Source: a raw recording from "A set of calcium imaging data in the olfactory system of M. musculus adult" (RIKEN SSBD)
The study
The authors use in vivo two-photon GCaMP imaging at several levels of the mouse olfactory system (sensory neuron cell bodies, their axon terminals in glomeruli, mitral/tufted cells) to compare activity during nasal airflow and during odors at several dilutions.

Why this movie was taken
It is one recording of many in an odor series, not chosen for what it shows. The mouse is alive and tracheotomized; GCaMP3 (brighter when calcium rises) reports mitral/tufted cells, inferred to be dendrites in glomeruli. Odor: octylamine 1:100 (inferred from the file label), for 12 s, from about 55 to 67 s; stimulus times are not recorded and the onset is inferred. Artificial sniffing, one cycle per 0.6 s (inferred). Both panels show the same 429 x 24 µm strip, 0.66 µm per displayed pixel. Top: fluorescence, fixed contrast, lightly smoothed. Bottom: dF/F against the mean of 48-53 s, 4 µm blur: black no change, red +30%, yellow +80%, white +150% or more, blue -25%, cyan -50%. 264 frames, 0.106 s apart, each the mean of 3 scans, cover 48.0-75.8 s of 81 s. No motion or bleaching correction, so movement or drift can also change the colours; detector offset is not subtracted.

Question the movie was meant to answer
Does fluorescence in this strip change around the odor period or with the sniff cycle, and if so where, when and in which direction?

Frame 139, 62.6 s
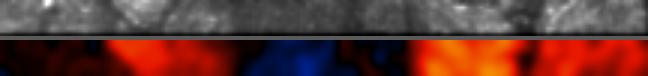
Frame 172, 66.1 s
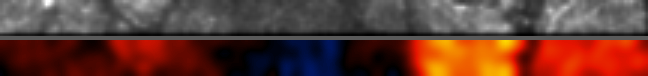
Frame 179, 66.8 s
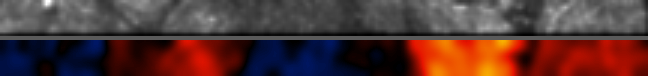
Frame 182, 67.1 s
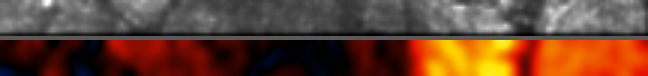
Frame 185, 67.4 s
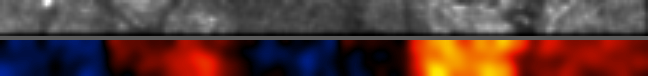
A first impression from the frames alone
One glomerular territory reverses its phase within the sniff cycle during odor and stays reversed afterwards. Seen (traces in the notes): before odor this neuropil pulses with the near end. From late odor onward it peaks when the near end is lowest, for example high at 66.3, 66.8 and 67.4 s and low at 67.1 s. The opposition is still present at 75.8 s, when its mean is back near baseline, so it is not simply a by-product of being bright. The other airflow-coupled pair, middle leading near end, keeps its timing, so the sniff clock has not changed. Inference: sniff-locked inhibition may have been added or strengthened, so calcium now rises between inhibitory pulses. Delayed or exhalation-phase input could look the same. A lasting phase shift after one odor exposure would be a short-term memory of the stimulus in dendritic timing.

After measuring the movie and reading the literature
Odor flips one glomerulus's timing against the sniff
In four of four recordings of one site, one small patch of olfactory bulb nerve endings switched, during a 12-second smell, from brightening in step with its neighbours at each puff of air to dimming when they brightened, and stayed switched for about 8 seconds after the smell, for reasons not tested.

First, the limits. No blank-air trial, other odor, sensory-terminal recording, receptor block, valve trace or axial motion measure was available. The cause is therefore untested, and all counts concern one patch, apparently in one animal.

A tracheotomized mouse has air drawn through its nose about every 0.6 s, and many glomeruli pulse with it even without odor. One patch right of the wedge pulses with the left end before odor and against it later. Over four of four movies, 44 of 44 cycles are in phase before odor, 12 of 12 in early odor, 1 of 40 late in odor and 0 of 44 afterwards. The sign changes 4 to 6 s after inferred onset. The last window examined, about 8 s after odor, is still reversed.

The change is local. Of 89 to 105 testable image columns per movie, exactly ten invert between pre-odor and late odor in each, all in this patch. Neighbours keep their sign, although the middle territory's lead shrinks by about 15 to 33 degrees in late odor. Each frame averages three scans, leaving 5.7 frames per cycle: enough for sign, too few for waveform. The inversion is the same with undivided fluorescence. Brightness does not explain it, and lateral movement is tiny.

My preferred cause is airflow-locked inhibition overtaking excitation, at about 40 percent. The rhythm shrinks to an amplitude not distinguishable from zero before regrowing inverted in three of four movies, and the patch brightens at odor offset in all four. Three results count against it. In the fourth movie the minimum stays about two standard errors above zero. The patch is brighter than rest throughout odor, so it is not simply held down. Reversal also persists near baseline brightness, where published suppression would be hard to see. Adapting sensory neurons are a serious rival, since habituation after long odor is attributed mainly to the periphery.

The bright territory also changes after odor, but it loses its lock rather than reversing reliably: 18 of 44 cycles are in phase, and inverted columns appear in two of four movies. Residual odorant washed out by clean air could contribute there and to persistence in the first patch, but cannot start a reversal during odor. Persistence is shown; "memory" is not. Every movie starts in the normal phase, with unknown trial intervals.

The nearest paper opened reports inhalation-linked suppression in mitral and tufted cells (PMC6597857). What is left is the mid-odor change of sign and its outlasting the odor. The likely source paper, on mechanosensory phase coding, could not be read and may already contain it.

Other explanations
None can be excluded by the decisive test, since sensory input was not imaged.

1. Sensory neurons adapt or enter depolarisation block, so input falls at each pulse and recovers between; about 27%. FOR: delay of seconds, rise at offset in 4 of 4; PMC4585128 attributes glomerular habituation after 30-s odor mainly to reduced peripheral input. AGAINST: B and F, more strongly driven, stay locked with unchanged sign throughout odor, 40/40 cycles each; receptor-specific block remains possible.

2. Clean-air pulses wash residual odorant from the nose; about 15%, for the post-odor phase. FOR: B loses lock only after odor while its mean stays high. AGAINST as sole cause: G reverses 6-8 s before odor ends.

3. Delayed or expiratory-phase excitation, or a second cell population taking over; about 15%. FOR: cycle averages are near-sinusoidal and cannot separate this from inhibition; the non-zero minimum in one movie. AGAINST: the patch reverses as one piece, though neuropil is mixed.

4. Artefact; about 3%. AGAINST: local, 4 of 4, same result in undivided fluorescence, small lateral shifts. Axial movement was not measured, but would have to act on this patch alone and start mid-odor.

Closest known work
NEAREST OPENED: PMC6597857 (Short and Wachowiak 2019; passages). Same: artificial inhalation, two-photon mitral/tufted GCaMP, falls locked to inhalation with odor or clean air; in mitral cells visible only when ongoing activity is high. Differs: single cells, 0.25 Hz, no within-trial change of sign in the passages read. It ascribes small post-odor transients to incomplete odor clearance (supports rival 2). LEFT AS NEW: one glomerular patch changing sign about 5 s into odor and keeping it about 8 s afterwards near baseline brightness.

PMC7378796 (passages): odor-evoked phase shift in putative mitral cells, crediting earlier work for phase advance. Differs: no delayed half-cycle reversal outlasting odor in the passages read.

PMC4585128 (passages): habituation after 30-s odor, recovering over minutes, attributed to the periphery. Amplitude, not phase.

PMC5179112, PMC3610170 (abstracts only): respiration-linked excitation then inhibition; sniff-timed mitral/tufted calcium.

Iwata et al. 2017: not available.

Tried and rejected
Shared clock drift: rejected; W, F and N keep their sign before, late and after odor in 4 of 4. Brightness alone: rejected by matched-mean frames, few per movie after odor. Display gamma, division by baseline, colour mapping: rejected. Lateral motion: at most 0.05 px. Saturation: below 0.07%. Local speck: rejected, all rows reverse. Smooth phase rotation: disfavoured in 3 of 4, open in 1. My first version said B reverses after odor: narrowed to loss of lock, 18/44 cycles in phase. Waveform shape to separate inhibition from late excitation: uninformative. Searches for persistence or afterimage: no matching title or abstract.

